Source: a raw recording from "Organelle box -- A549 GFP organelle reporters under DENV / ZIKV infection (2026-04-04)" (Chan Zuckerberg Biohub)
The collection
Live A549 human lung adenocarcinoma cells, each well carrying one GFP-tagged organelle marker, were imaged in 3D every 6 h on a spinning-disk confocal, uninfected or infected with dengue or Zika virus, to follow organelles over time. With this marker there is one well per condition and nine fields per well; fields of one well may overlap and are not independent replicates.
This movie: one field of the dengue well, D2. Left, GFP-tagged EDC4, a P-body marker, in grey. Right, label-free phase of the same field, one plane, reconstructed from brightfield. Five frames, at 0, 6, 12, 18 and 24 h after the first; filming began a few hours after virus was added, exact delay and dose not given. Scale 0.352 µm per pixel. GFP is a maximum projection that may not span the whole cell depth, reduced in size, with gamma 0.7 and fixed contrast; the brightest parts can saturate. There is no correction for bleaching, drift or focus. No channel reports which cells are infected, and cells can move, divide or detach unseen between frames. Nobody chose this field for what it shows.

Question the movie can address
How do the EDC4 signal and the cells look over 24 h in a dengue-infected well, and does anything change?

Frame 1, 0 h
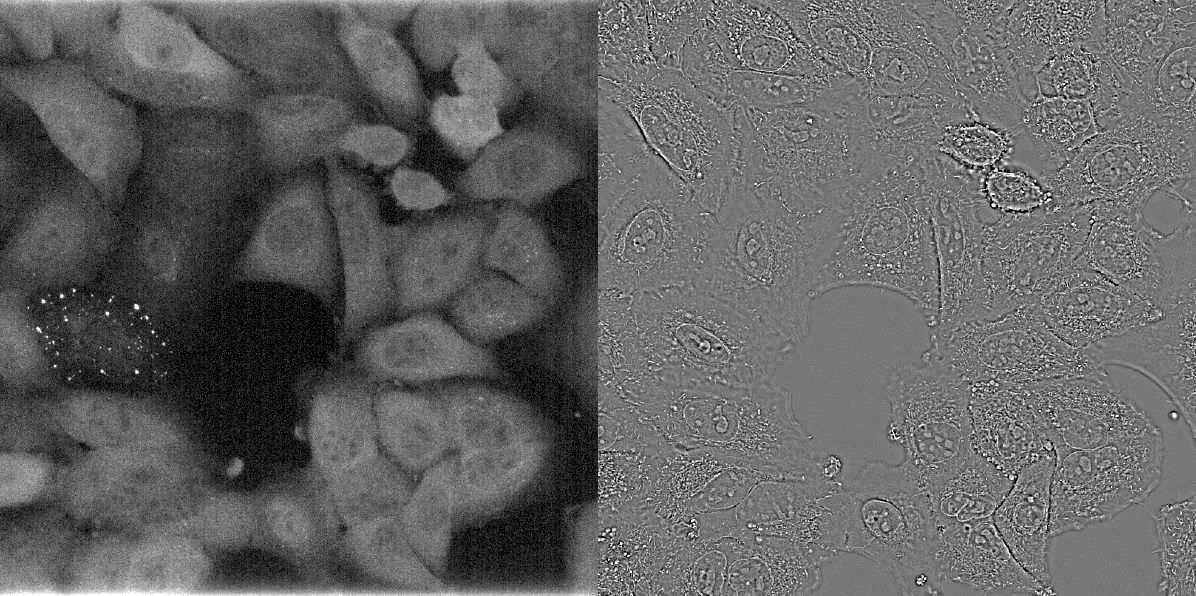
These A549 lung epithelial cells carry GFP on EDC4, the scaffold that helps bring the decapping enzyme DCP2 together with its activator DCP1. EDC4 exchanges between the cytosol and P-bodies, membraneless RNA-protein condensates that hold translationally repressed mRNAs and decay factors. Dengue's capped RNA genome is translated and copied in the cytoplasm on ER-derived membranes, so it meets this machinery. In other work, flaviviruses stall the exonuclease XRN1, and some reports describe fewer P-bodies late in infection. The movie asks whether P-bodies or cell health change over the next 24 h.

At the start, one cell left of the large gap holds dozens of bright puncta, probably P-bodies, scattered around its nucleus over a dim diffuse background. Most neighbours show diffuse GFP with only a few faint specks, and their nuclei are nearly as bright as the cytoplasm, with darker nucleoli. That is unexpected for a mainly cytoplasmic scaffold, so cleaved tag, autofluorescence or uneven tagging may contribute. The contrast between cells could reflect expression or stress, and cannot identify infection.

Most cells are flat and well spread in a patchy monolayer, with intact nuclei and nucleoli. Two compact neighbours are rounded, perhaps newly divided or loosely attached; widespread cell damage is not evident.

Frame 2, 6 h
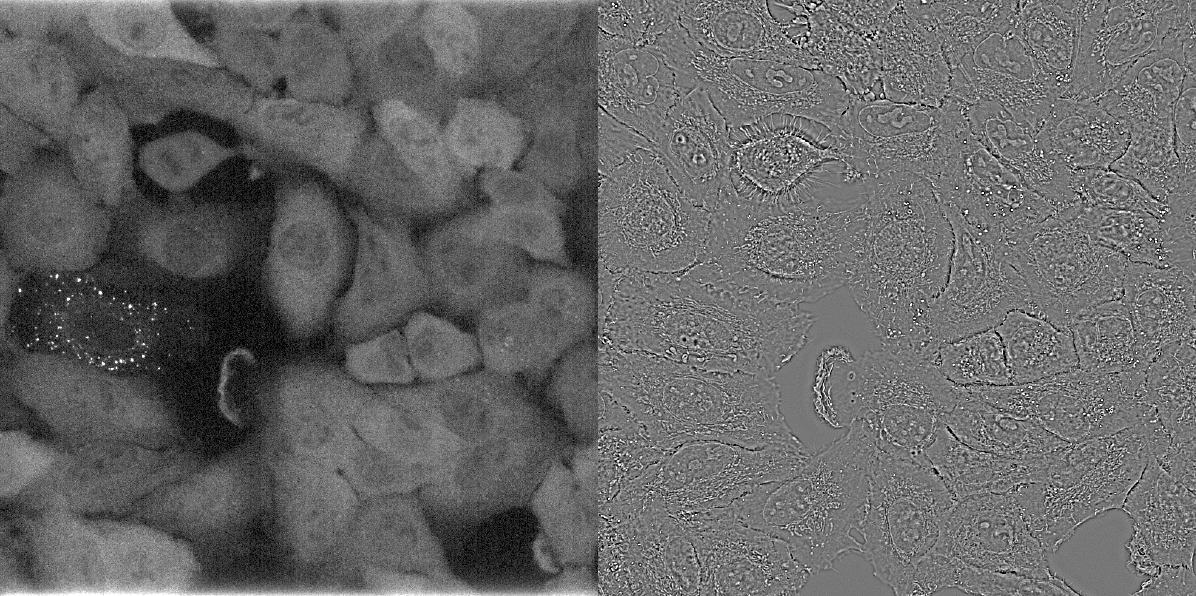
The cells are still moving, spreading and probably dividing, with no general loss of P-bodies. The strongly punctate cell, followed by its position beside the gap, keeps dozens of EDC4 condensates around its nucleus. They now look more like a perinuclear ring with many finer spots, perhaps because P-bodies exchange, fuse and split or because the cell flattened. Its neighbours remain diffuse. Fine specks have faded in some cells to the lower right of the gap, while one cell keeps a small cluster; spreading or focus could explain this as readily as dengue.

Neighbouring cells have advanced into the gap, narrowing it. Two compact, abutting cells lie where one larger cell was, probably daughters of an unseen division. The earlier rounded pair is no longer rounded there, so respreading is plausible but untracked. Elsewhere a cell has contracted, leaving radiating retraction fibres that can precede mitosis or follow weakened adhesion. A thin crescent in the gap may be a migrating cell fragment. None of this identifies infection.

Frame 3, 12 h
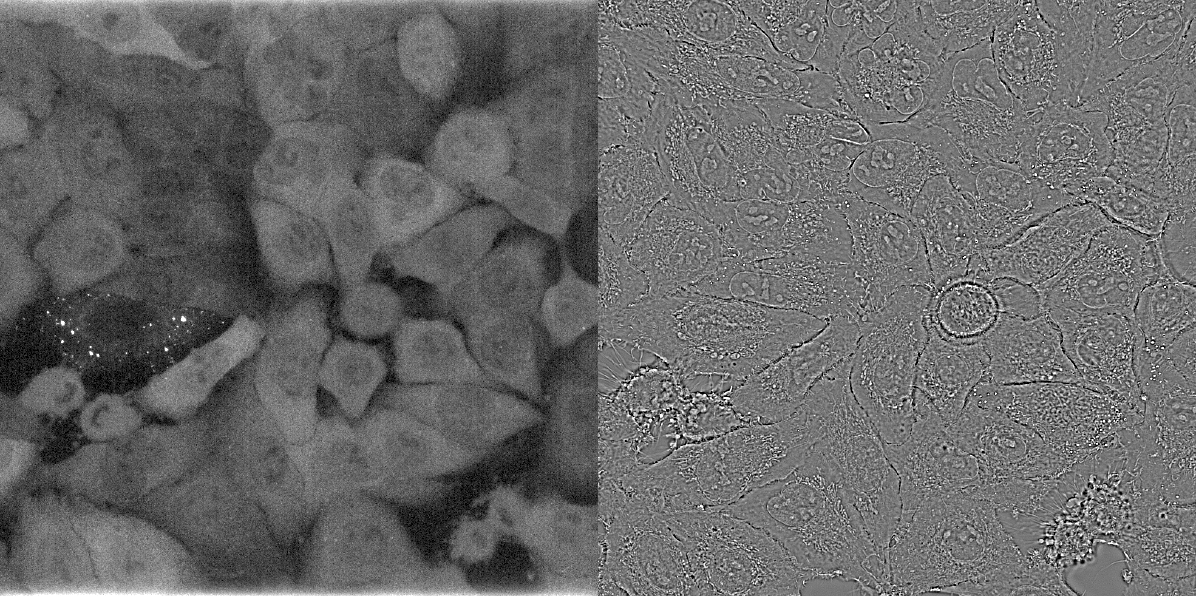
Two cells are probably completing division while the layer fills the main gap. Just below the punctate cell, a rounded pair sits close together, each member with a curved dark band that excludes GFP. The bands face each other about 11 µm apart across a cleft, as separated chromosome sets do in telophase. Beside the lower-right gap, two joined bodies carry similar parallel dark bands, also about 11 µm apart. Both pairs look granular and blebbing in phase, with retraction fibres, which alone could suggest apoptosis; but dividing cells also bleb at their poles (PMC8065111), and GFP is otherwise fairly even in them. The lower-right pair blebs more heavily, so its division is less certain.

Near the centre a cell has become smoothly round, with even GFP and no visible nuclear outline, so mitosis is likelier than death. The cell with retraction fibres is no longer contracted there, so it may have divided or respread.

The punctate cell keeps its P-bodies, with fewer small spots and some larger ones, perhaps through fusion, though focus could contribute. Its diffuse GFP is dimmer than its neighbours', so higher total expression alone does not explain its puncta; more of its tag may be in condensates, or the neighbours' glow may not be intact EDC4.

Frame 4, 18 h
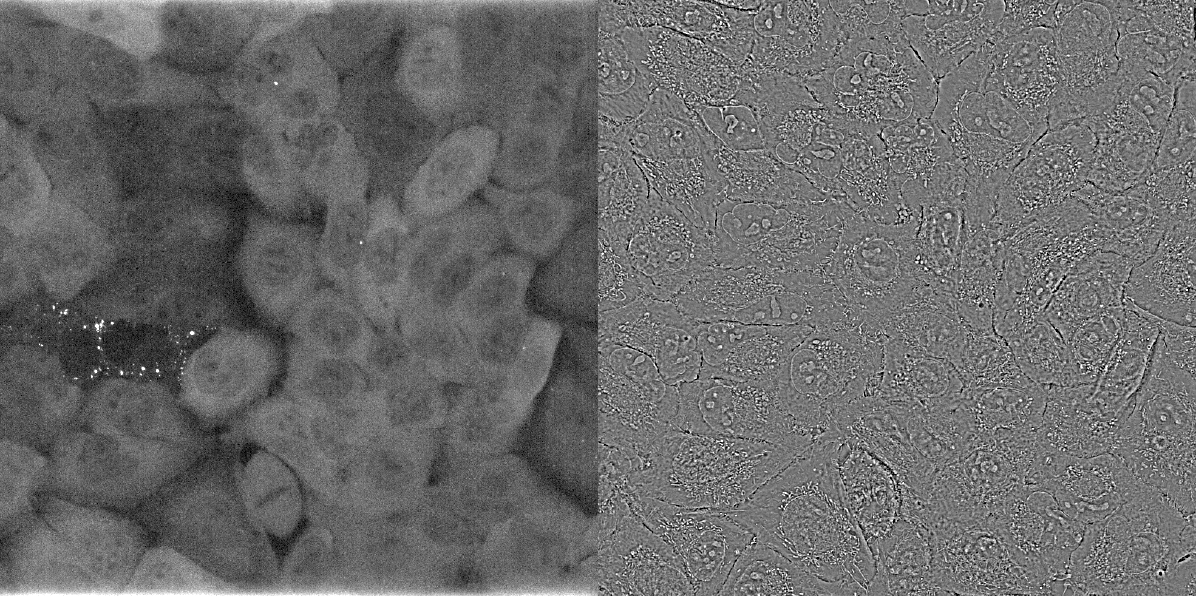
The layer is still proliferating and has become confluent. Near the lower centre a cell is in metaphase: its aligned chromosomes exclude GFP as a dark bar that stops short of the cell edges, while the tag fills the cytoplasm evenly. The round cell seen at 12 h has gone, and flat nucleated cells occupy its place, which supports mitosis without proving it. At the sites of both blebbing pairs, flat cells with intact nuclei now lie where the rounded bodies were. This fits daughters that respread after division, though loss and replacement by neighbours cannot be excluded. No dying cell is evident.

The punctate cell's position now shows two nuclei in phase, two dark areas in GFP, and EDC4 puncta around both and in a line between them. A dark cell border in phase runs between the nuclei along that line, so two cells are likelier than one binucleate cell. The punctate cell probably divided unseen, though an arriving neighbour is possible. In other cells P-bodies dissolve before mitosis and reassemble late in cytokinesis, with no memory of the mother's number (PMC3534667), so a shared punctate state would have to be rebuilt in each daughter. Elsewhere a few cells show one or two bright puncta, too few to indicate a general response to dengue.

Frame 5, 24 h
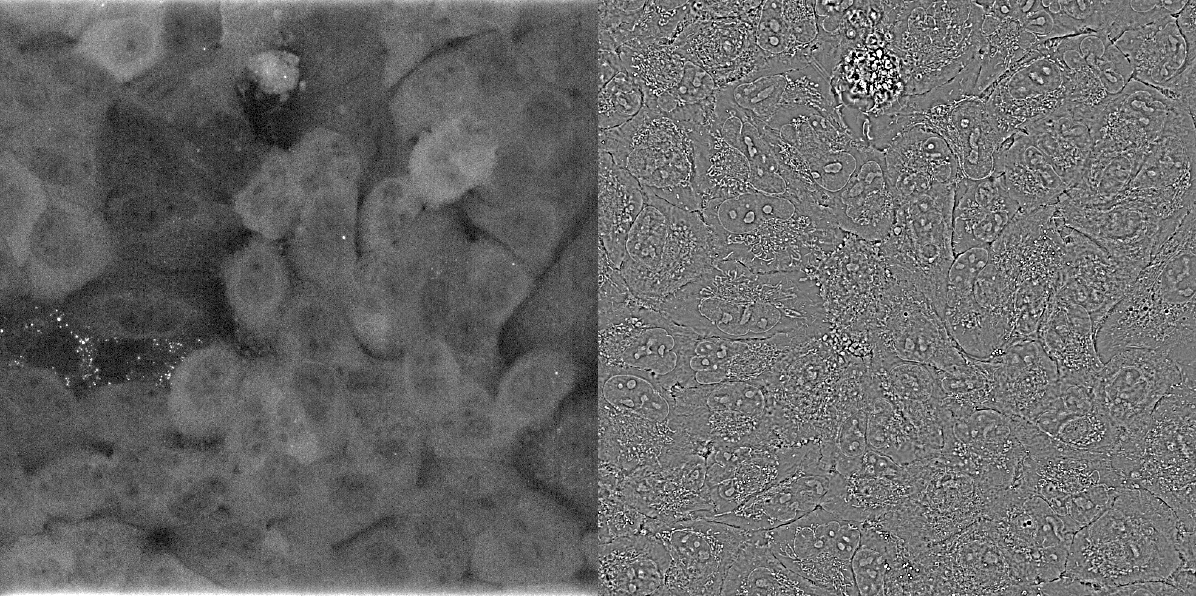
The layer stays confluent and mostly healthy, but one cell is now probably dying. Near the top centre, where a flat cell with at least two nuclei and one bright EDC4 punctum lay at 18 h, a cell has shrunk into a granular, blebbing body, its GFP concentrated into lumps and the space beside it newly empty. No chromosome plate or paired bands are visible in it, so apoptosis fits better than division; its several nuclei suggest an earlier failed division as one possible cause. A bright spot persists in it, but could be a P-body or collapsed debris. The 18 h metaphase cell is no longer rounded; spread cells occupy its place, consistent with completed division.

The strongly punctate pair still surrounds two dark nuclear areas, and the line of puncta between them has broadened into a looser cluster. Its condensates persist, perhaps redistributing as the cells spread. Most neighbours remain diffuse, with only isolated specks.

Over 24 h, this field therefore shows repeated division and spreading with one probable death, and no general P-body gain or loss. A similarly punctate cell, followed by two, also appears in an uninfected well of the same experiment, so the phenotype does not require dengue. With so few punctate cells and no infection marker, a dengue effect can be neither shown nor excluded.

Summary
EDC4 scaffolds the decapping machinery and exchanges between cytosol and P-bodies, condensates of repressed mRNAs and decay factors. Dengue RNA is translated and copied in the same cytoplasm. At 0 h, one cell beside the gap held dozens of EDC4 puncta, while most neighbours showed diffuse GFP with few specks. By 6 h, cells were spreading into the gap, and the punctate cell kept its condensates. At 12 h the main gap had closed. Two blebbing pairs, one below the punctate cell and a less certain one beside the lower-right gap, carried facing dark bands about 11 µm apart and were probably in telophase. Another rounded cell was probably in mitosis. By 18 h spread, nucleated cells lay at both pairs' sites, and another cell was in metaphase. The punctate cell's position now showed two nuclei with a border between them, probably daughters of an unseen division. At 24 h their puncta persisted, finer and fainter, perhaps through partitioning, bleaching or focus. One cell with several nuclei was probably dying, but the layer stayed confluent.

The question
The movie answers this partly. All five frames show the same contrast: one cell, later a probable pair, carries many EDC4 puncta, while most others stay diffuse with isolated specks. There is no general gain or loss of P-bodies. The cells do change: they fill the gap by 12–18 h, several probably divide (telophase pairs at 12 h, a clear metaphase at 18 h), and one probably dies (24 h). Whether dengue causes any of this is not answered. Three fields of an uninfected well also show division and rounded, blebbing cells, and one holds an equally punctate cell, later two. None of these features therefore needs virus, but one well per condition cannot exclude an effect. Infected cells are unmarked, few cells have countable puncta, and six-hour gaps hide individual histories.

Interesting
1. Abundant puncta stay within one cell position and then a probable daughter pair, and the same occurs in an uninfected field. This could be a heritable difference in tagging or expression rather than infection. Persistence is clear, inheritance moderately likely; in other cells P-body number itself is not remembered through mitosis (PMC3534667). Clonal sorting, genotyping of the tag, and co-staining for DCP1A and endogenous EDC4 would test it.

2. In diffuse cells, GFP fills the nucleus almost as strongly as the cytoplasm, in uninfected fields too. Cleaved tag or autofluorescence may explain this better than dispersed P-bodies. The pattern is clear, its cause unknown. Untagged parental cells, a GFP immunoblot and EDC4 knockdown would separate these.

3. At 18–24 h, many puncta gather between the two dark nuclear areas. At 18 h a phase border runs along the line of puncta, so condensates probably collect in the narrow cytoplasm beside the border of two daughters. The clustering is clear, the border fairly clear, and active positioning a guess. A membrane dye, 3D stacks and imaging every few minutes, with and without nocodazole, would show whether microtubules position them.

